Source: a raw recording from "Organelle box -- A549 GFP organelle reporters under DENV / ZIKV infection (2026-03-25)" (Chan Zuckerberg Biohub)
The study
Live A549 human lung adenocarcinoma cells, each well carrying one GFP-tagged organelle marker, were imaged in 3D every 6 h on a spinning-disk confocal in two uninfected wells, one Dengue-virus well and one Zika-virus well.

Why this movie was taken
It is one of 8 fields with this marker in the Zika-virus well (D3), part of a collection for comparing organelle reporters with and without infection; it was not chosen for what it shows. Left panel: GFP-tagged ACTB, a marker for the actin cytoskeleton, as a maximum projection that may not span the cells' whole depth, shown reduced in size with gamma 0.7 and fixed contrast; the brightest parts can saturate. Right panel: label-free phase of the same field, one plane, reconstructed from brightfield. No channel reports which cells are infected. There are only 4 frames, at 0, 6, 12 and 18 h after the first; filming began a few hours after virus was added, dose not given. Scale 0.353 µm per pixel. Cells can move, divide or detach unseen between frames. Bleaching, drift and focus are not corrected. Fields of one well may overlap and are not independent replicates.

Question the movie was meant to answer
Do the GFP-ACTB signal, cell shape, cell number or phase texture change over 18 h in the Zika-virus well, and does any change differ from the uninfected wells?

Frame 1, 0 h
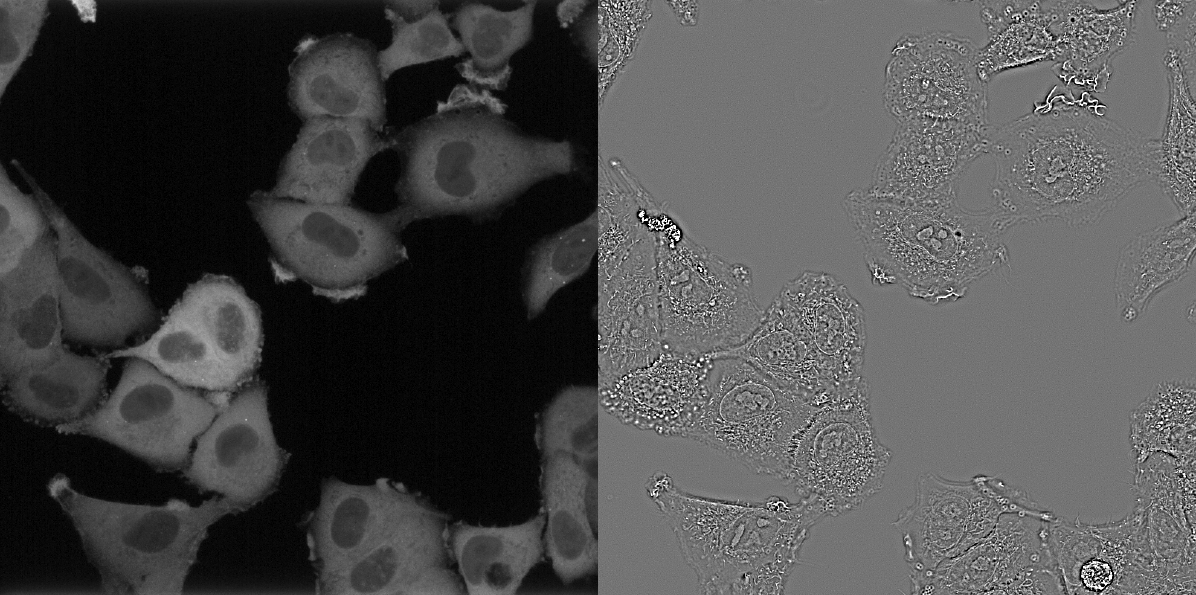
These A549 lung epithelial cells shape themselves with actin, which cycles between soluble monomers and filaments. Branched networks push out lamellipodia and ruffles, bundles form spikes, and contractile cortex and stress fibres hold tension against neighbours and substrate. GFP-ACTB joins both pools, so its signal shows where actin is, not only where it is polymerised.

Here the tagged actin is mostly diffuse through the cytoplasm and lower in the nuclei, with few distinct stress fibres, suggesting a large soluble pool or filaments too fine to resolve. It concentrates in ruffles and short spikes at free edges, and in a ruffled tip on one tapering cell, so protrusion machinery is assembled. The cells are spread in small islands with open substrate between them, and phase shows nucleoli and granular cytoplasm. One bright cell appears binucleate; its brightness probably reflects higher reporter expression. A round granular body in a lower cell, matching a dark patch in the actin signal, could be a vacuole or engulfed debris.

Zika virus replicates on ER membranes, and in other cells it rearranges the cytoskeleton and can cause vacuolation and death, often after a day or more. A few hours after virus addition, nothing here identifies an infected cell; this is the baseline for later changes.

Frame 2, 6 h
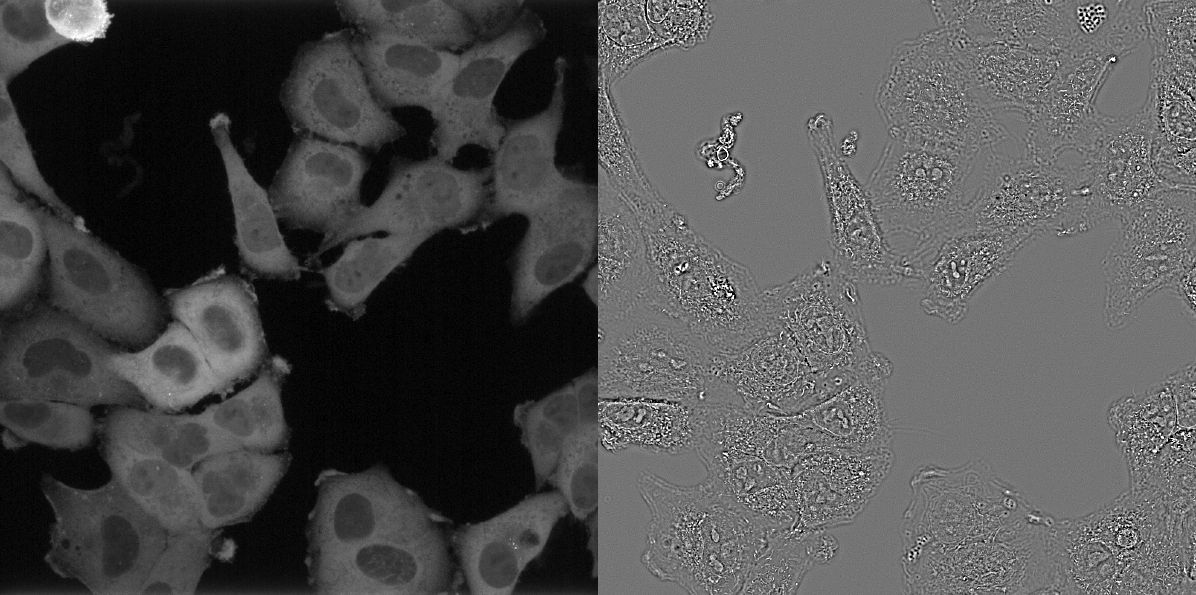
The cells keep crawling and probably dividing, with no clear shift towards virus-induced damage. In the upper island, two cells keep their places, but the lowest ruffled cell and its large neighbour have been replaced by a ruffle-tipped spindle cell and two elongated cells joined by thin actin-containing strands. These have paler nuclei: GFP-ACTB there is about 0.8 of the cytoplasmic level, against about 0.55 in the two cells they replaced. That fits recent division, with the strands as retraction fibres or lingering bridges between sisters, but six hours is too long to trace every cell.

The cluster below the bright pair now holds four closely packed nuclei where about two lay before, which fits division, though migration could contribute. These nuclei too have risen, from about 0.5 to 0.7–0.8; they may have trapped cytoplasmic actin when re-forming after mitosis, or the cells may be thinner. The "binucleate" bright cell now shows a boundary, so it was probably two sister cells. A very bright, poorly spread cell at the upper edge has a bristly margin but still shows a nuclear outline, which argues against mitosis. The granular body in the lower cell looks smaller, and its host remains attached.

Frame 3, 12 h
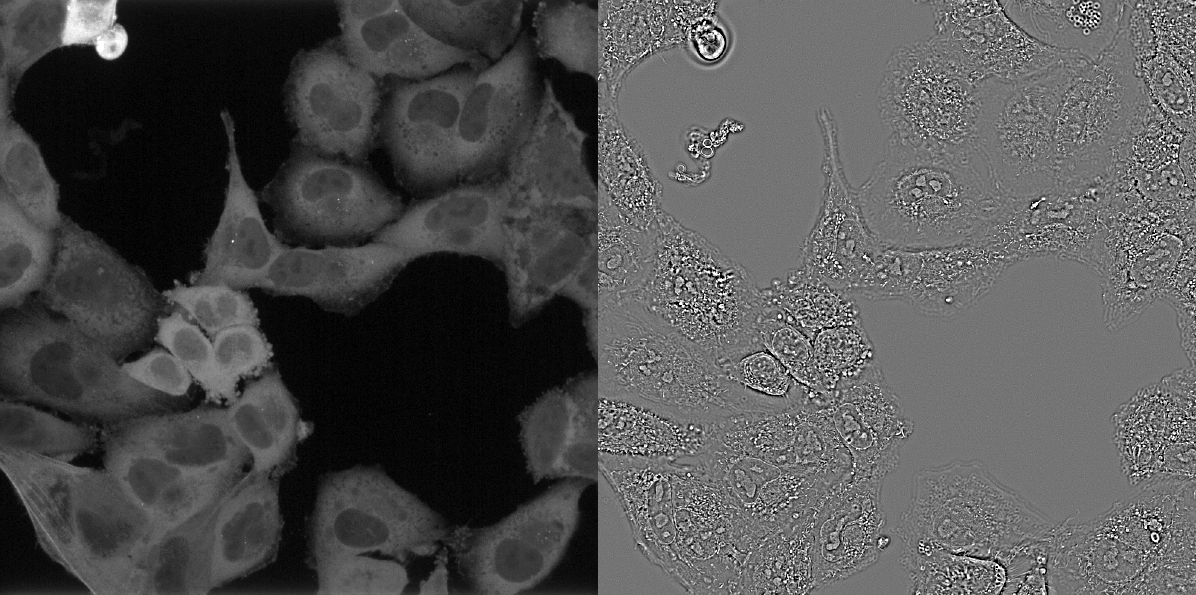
The first clear disturbance of the cytoplasm appears. In two neighbouring cells at the right end of the upper island, ragged patches beside the nuclei now exclude GFP-ACTB and leave the remaining actin in clumps, and a large cell left of the spindle cell is mottled, with coarse granules in phase. Swollen or crowded membranes probably displace the actin; virus-induced ER remodelling is one candidate and stress another, because no channel reports infection.

Division continues alongside. The bright sister pair has become four cells covering about the same area, roughly 1,300 µm², best explained by both sisters dividing within the same six hours, since sisters often inherit similar cycle timing. Their knobbly, actin-rich margins probably reflect blebs and short protrusions as they respread. Their nuclei hold about 0.6–0.7 of the cytoplasmic actin signal, against about 0.5 in their mothers, while several nuclei in the cluster below have become darker again. This supports actin being trapped at mitotic exit and then exported, although cell thickness may contribute. In the lower group, one cell has a thick edge, retraction fibres and no dark nucleus, as if near mitosis.

At the lower free margin, a cell now carries parallel stress fibres, indicating contractile tension across its adhesions. The spindle cell's ruffled tip has narrowed to a thin tail, and elongated cells form a continuous bridge. The very bright upper cell now abuts a refractile round body about 12 µm across, perhaps a dying cell or fragment; one such body cannot be attributed to virus.

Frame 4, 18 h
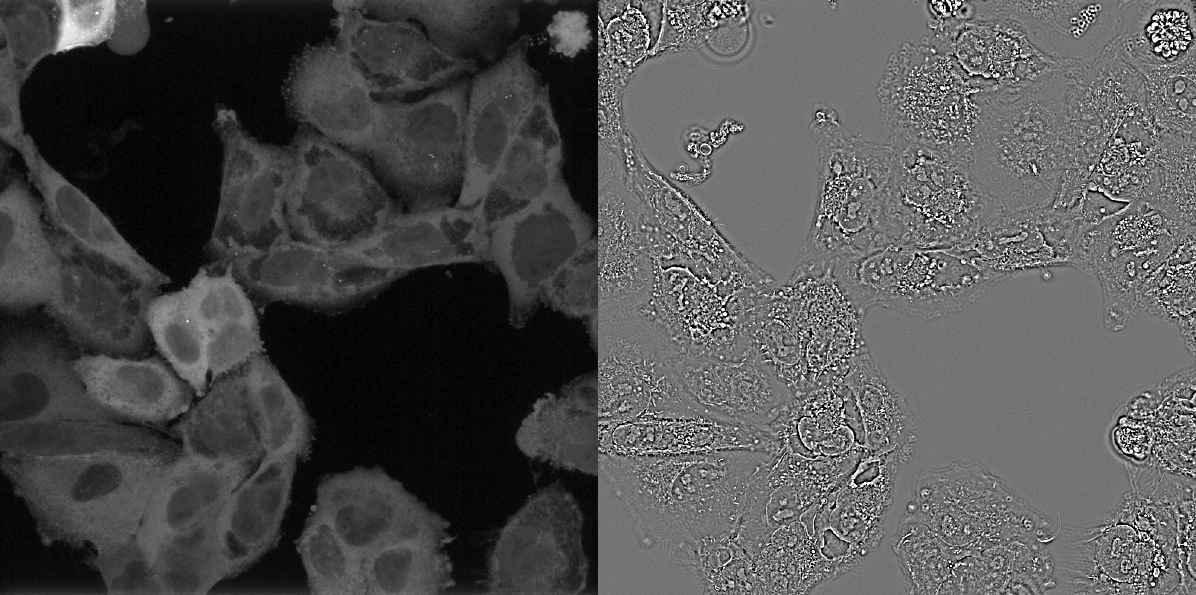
The actin-poor zones have spread to many cells. Ragged areas excluding GFP-ACTB now lie beside the nuclei of the former spindle cell, its bridge neighbours, cells at the top and right of the upper island and the large cell to their left, where phase is coarsely granular. Three fields from the uninfected wells show no such ragged zones at this time, only a few round vacuoles, whereas two other Zika-well fields do, so infection is now the favoured explanation. In other cells Zika virus builds factories of deranged ER while the cytosol outside looks normal (PMC8435300), which would displace actin in this way. Lysosomes, lipid droplets or stress could still contribute, and no single cell is shown to be infected.

The bright quartet argues against general collapse. Three of its cells form a cohesive patch and the fourth has elongated and spread, and their margins are less knobbly. Only one of the four nuclei has become as dark as its mother's; the others stay pale, so export is slow, or thickness sets their brightness. The spindle cell has not retracted: its tip is still anchored where it was, now ruffled again, while the nucleus has moved about 16 µm towards it and the body has widened behind it.

A lobed, granular round body at the upper right is probably an apoptotic cell. The body beside the very bright upper cell has grown to about 15 µm and dimmed about fivefold, consistent with swelling and leakage. At the right margin another cell is drawing back, with a rounded, refractile edge and retraction fibres. None of these losses can be assigned to virus.

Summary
A549 cells cycle actin between monomers and filaments: branched networks push ruffles forward, while contractile cortex and bundles retract edges and resist pull. GFP-ACTB reports both pools; here most of it stays diffuse, with local ruffles, spikes and occasional stress fibres. At 0 h the cells form spread islands. By 6 h two upper-island cells have been replaced by slender cells with pale nuclei, and the cluster below the bright pair is more crowded, both probably through division. By 12 h the bright sisters have become four small, knobbly cells, best explained by two divisions; a cell at the lower margin carries stress fibres; and two cells at the right of the upper island already have ragged, actin-poor zones beside their nuclei. By 18 h such zones occupy much of the upper island and a large cell to its left. The spindle cell's body has moved up behind an anchored tip. One probable apoptotic body is present, a small round body has swollen and dimmed, and one marginal cell is drawing back. Most cells remain attached.

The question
Partly yes. GFP-ACTB shows no general loss or collapse, and division continues, most clearly in the bright quartet between 6 and 12 h. The strongest change is exclusion of GFP-ACTB from perinuclear zones, absent at 6 h, present in a few cells at 12 h and in many at 18 h. Two other Zika-well fields show it at 12 and 18 h; three fields from the two uninfected wells do not. Phase texture diverges too: at 18 h the strongest local contrast inside cells is about 1.4–1.6 times higher in the three Zika fields than in the three uninfected ones, having been similar at 0 h, and this holds against an uninfected field of equal coverage. Between 12 and 18 h cell coverage changes little here (58 to 59% of the field) and in the other Zika fields (+2 and −4 points), but rises 7–15 points in the uninfected fields. Virus-induced membrane remodelling is the best explanation. Focus, crowding and well effects remain possible, because there is one Zika well and its fields are not independent, and infected cells are not marked. Survival does not exclude infection: wild-type A549 kept their confluence for six days after low-dose Zika infection (PMC7349056).

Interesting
1. The actin-poor zones appear first in neighbouring cells and later in much of the island, whereas the bright quartet largely lacks them. This could mean local viral spread, or a shared stress or lineage. The exclusion and its absence from the sampled uninfected fields are clear; its cause is probable, not shown. Stain for Zika NS3 or dsRNA with ER, lysosome and lipid markers, and score all wells blind.

2. The bright sisters apparently divided within one interval. Their nuclei held about 0.5 of the cytoplasmic actin signal, their daughters' about 0.6–0.7 at 12 h, and by 18 h only one daughter's nucleus was as dark again; the cluster nuclei rose at 6 h and partly fell by 12 h. That suggests actin trapped at mitotic exit, then exported by exportin-6, the known actin exporter (PMC7140684), at varied rates. Division is likely, trapping less certain. Image every 5–10 min with a nuclear marker and a cell-cycle reporter, correct for thickness with a soluble fluorescent protein, and block exportin-6.

3. The lower cell group shows at least three nuclei within one apparent actin outline at 18 h. Phase shows a border between its two nuclei at 0 h, and at 12 h the lower cell looks close to mitosis, so division of one of two tightly apposed cells fits better than fusion or failed cytokinesis. Confidence is moderate. Inspect the original z-stack, then use a membrane stain and frequent imaging.

